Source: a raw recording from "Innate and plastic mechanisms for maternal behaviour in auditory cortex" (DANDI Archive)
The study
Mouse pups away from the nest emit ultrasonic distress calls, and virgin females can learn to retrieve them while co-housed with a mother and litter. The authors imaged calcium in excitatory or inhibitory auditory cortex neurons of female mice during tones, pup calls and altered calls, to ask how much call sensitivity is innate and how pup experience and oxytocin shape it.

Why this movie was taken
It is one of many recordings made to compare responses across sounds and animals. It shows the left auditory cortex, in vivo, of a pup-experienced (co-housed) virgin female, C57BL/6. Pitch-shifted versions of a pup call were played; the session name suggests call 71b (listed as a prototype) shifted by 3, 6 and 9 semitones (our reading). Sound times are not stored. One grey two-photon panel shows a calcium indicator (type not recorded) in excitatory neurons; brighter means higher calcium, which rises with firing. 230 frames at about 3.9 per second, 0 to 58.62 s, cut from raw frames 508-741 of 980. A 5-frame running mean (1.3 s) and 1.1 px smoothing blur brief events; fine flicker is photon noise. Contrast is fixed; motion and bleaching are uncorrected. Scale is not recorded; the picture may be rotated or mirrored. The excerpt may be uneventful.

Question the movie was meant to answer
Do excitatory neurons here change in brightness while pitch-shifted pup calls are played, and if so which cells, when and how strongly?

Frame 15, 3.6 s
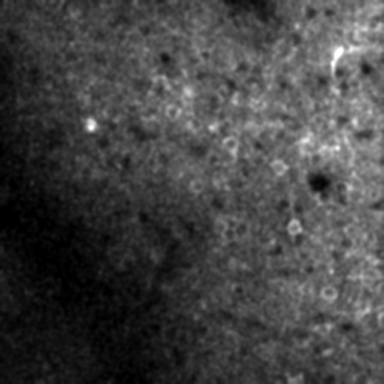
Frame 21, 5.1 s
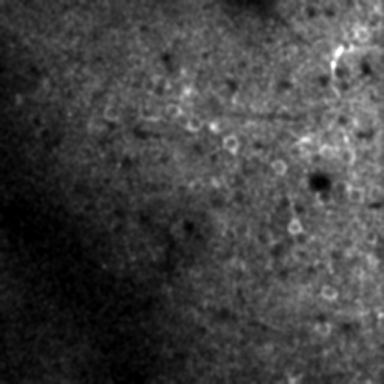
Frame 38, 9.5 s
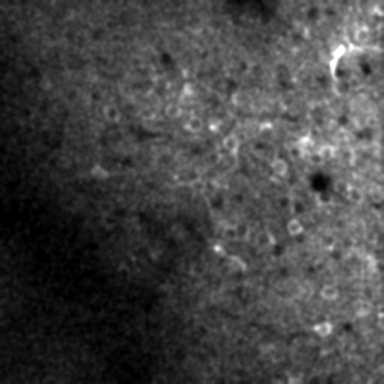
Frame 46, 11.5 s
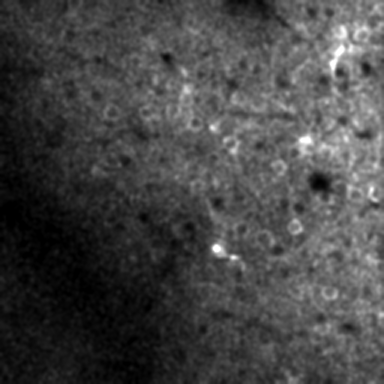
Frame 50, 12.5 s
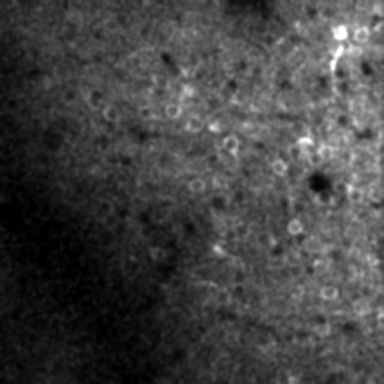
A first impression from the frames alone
One excitatory neuron bursts on three of six beats of a regular cycle of about 40 frames and skips the others. Frames show the same spot bursting with peaks at about 3.8, 24.3 and 55.0 s and dark between bursts. Onset gaps of 20.4 and 30.7 s are close to 80 and 120 frames, so one grid of about 40 frames (10.2 s) fits all three. It is dark near the grid times of about 14 and 45 s, and shows at most a faint patch near 34.6 s. Inference: a sound is delivered about every 40 frames and this cell answers only some pitch shifts (tuning), or it answers all shifts unreliably. A responder that is nearly all-or-none across 3-semitone steps would bear directly on how tightly pup-call sensitivity is tuned. Three events are few, and the grid was found after the fact.

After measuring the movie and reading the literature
One neuron flares at evenly spaced moments
In a mouse hearing pitch-shifted pup cries, one auditory cortex neuron flared strongly at three of six evenly spaced moments that were probably sound presentations; whether the sounds caused the flares, and whether it skips the others through pitch preference or unreliability, cannot be tested without the stimulus list.

What decides this finding could not be tested: sound times, pitch order and the rest of the recording are not available here.

What is seen is solid. A compact cell body in the dim part of the field brightens to 3.5-4 times its resting level at 3.8, 24.3 and 55.0 s. Onsets agree to within half a frame modulo 40 frames. A weak, diffuse fourth rise lies at the same phase, and two beats are empty. That is 3 of 6 beats strong. Image motion is no greater at burst beats than at skipped ones, and the averaging can blur bursts but not space them.

Three events cannot prove a rhythm: with a free period they fit 15% of the time. This cell is 1 of 141 active sites in six movies, and 1 of the 6 sites with three or more bursts; none of the other five follows the beat. So I looked for outside support for a 40-frame sound cycle. Recording lengths are all 40n+20, suggestive but weak. With the cell masked, the field brightens at 5 of 6 beats here, and in mouse EV42 at 4 of 6. Over the five other movies p is about 0.01, but without EV42 it is 0.08, and the two other movies of this same mouse show no clear effect. I infer that a sound came every 10.24 s, at 0.8.

Why the neuron skips beats is unknown. Its bursts fall on the three largest network responses of six (chance 1 in 20), and the wider activity map is slightly more alike on those beats. Better-liked sounds and better-responding network states both predict this. A fixed rotation of three sounds would repeat every third beat; field responses hint at it (p=0.038, exploratory), while this movie alone (p=0.34) and the neuron (p=0.33) do not show it. The neuron is silent in another pitch-shift recording and a tempo recording of the same field, which fits narrow tuning, changed excitability or spontaneous firing.

Rare, strong responders in a mostly quiet auditory cortex are established (PMC2214813), and pup-call reliability changing with motherhood is discussed in PMC5830453. What is left is one example cell. The source paper could not be opened. The pitch-tuning claim is neither shown nor excluded; the stimulus log with all trials would settle it.

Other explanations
1. Unreliable or state-gated response (0.45). For: burst beats are the three largest of six field steps. Against: sounds that drive the whole field better would give the same result.
2. Pitch preference (0.25). For: two other sites also respond at beats 15 and 18 (279,42 and 167,139); field steps over four pitch movies repeat at lag 3 (p=0.038, lag 2 p=0.83; one of several subsets tried, uncorrected, after the fact). Against: main movie alone p=0.34 and the cell itself p=0.33; beat 13 strong and 16 weak would be the same sound in a three-sound rotation; silent on six beats of another pitch-shift movie, whose call and shifts are unknown to us.
3. Spontaneous bursts, accidental spacing (0.18). For: three events fit some period 15% of the time; 1 of 6 multi-burst sites fits, 0 of 5 others. Against: field steps at the same beats.
4. Movement, arousal or focus (0.05). Image path over the 8 frames after each beat: 1.37, 1.65, 0.30, 2.43, 0.92, 0.78 px for beats 13-18; median of any 8 frames 0.91, 90th percentile 2.55. Burst beats do not move more than skipped beats. Body movement and pupil were not recorded, so arousal without image motion is untested and counts under rival 1.

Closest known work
Nearest opened: PMC2214813 (passages). Awake rat auditory cortex: sounds drive high firing in under 5% of neurons at any instant and most neurons are mostly silent. Same: a rare strong responder in a quiet field. Differs: electrophysiology, generic sounds. Left as new: one example cell during pitch-shifted pup calls, no new principle.
PMC5830453 (opened at passages): pup-call responses in maternal A1; cites more reliable single-neuron responses in mothers; call-tagged neurons had low selectivity among pup calls. Differs: tagged-cell patch recordings, no pitch shifting in the passages read.
PMC7459331 (opened at passages): sparse layer 2/3 cells with large calcium bursts to trained sounds, at 80% or more of trials. Differs: trained and reliable.
PMC12866753 (abstract only): response dampening in sleep is coordinated across auditory cortex neurons; bears on the state rival.
PMC11538960 (opened at passages): no match in the passages. PMC8387235 and PMC13321355, opened at passages: cite the source study.

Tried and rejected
- Same cell in two other recordings of its field: silent.
- Event-onset phase test per movie at threshold 7: EV42 ranks 1 of 40, but main 13, rec_15980536 40 (0 of 19 events in phases 1-5), rec_15980535 31, EV27 31. NV84 was not in that test.
- Field phase 0 rank of 40: main 2, EV42 3, EV27 3, rec_15980535 11, NV84 11, rec_15980536 13.
- Clock without EV42: p=0.08.
- Field folding in single movies: other periods score higher than 40 in 5 of 5 movies folded.
- Three-sound rotation: pooled p=0.038, main p=0.34, cell p=0.33.
- Beat-map similarity above off-phase controls in main (0.083 vs maximum 0.058, cell included), EV27 (0.063 vs 0.014), barely EV42 (0.066 vs 0.065); not in the two other EV30 movies.
- Could processing have made it? The 5-frame mean and smoothing only widen and lower a burst and cannot create a 40-frame period; they round onset times by 1-2 frames and hide spike counts. It is one plane, with no projection. The excerpt is 234 of 980 raw frames, 6 beats, so 3 of 6 may not represent the recording.
- A check failed on missing edge values and was rerun with them filled.

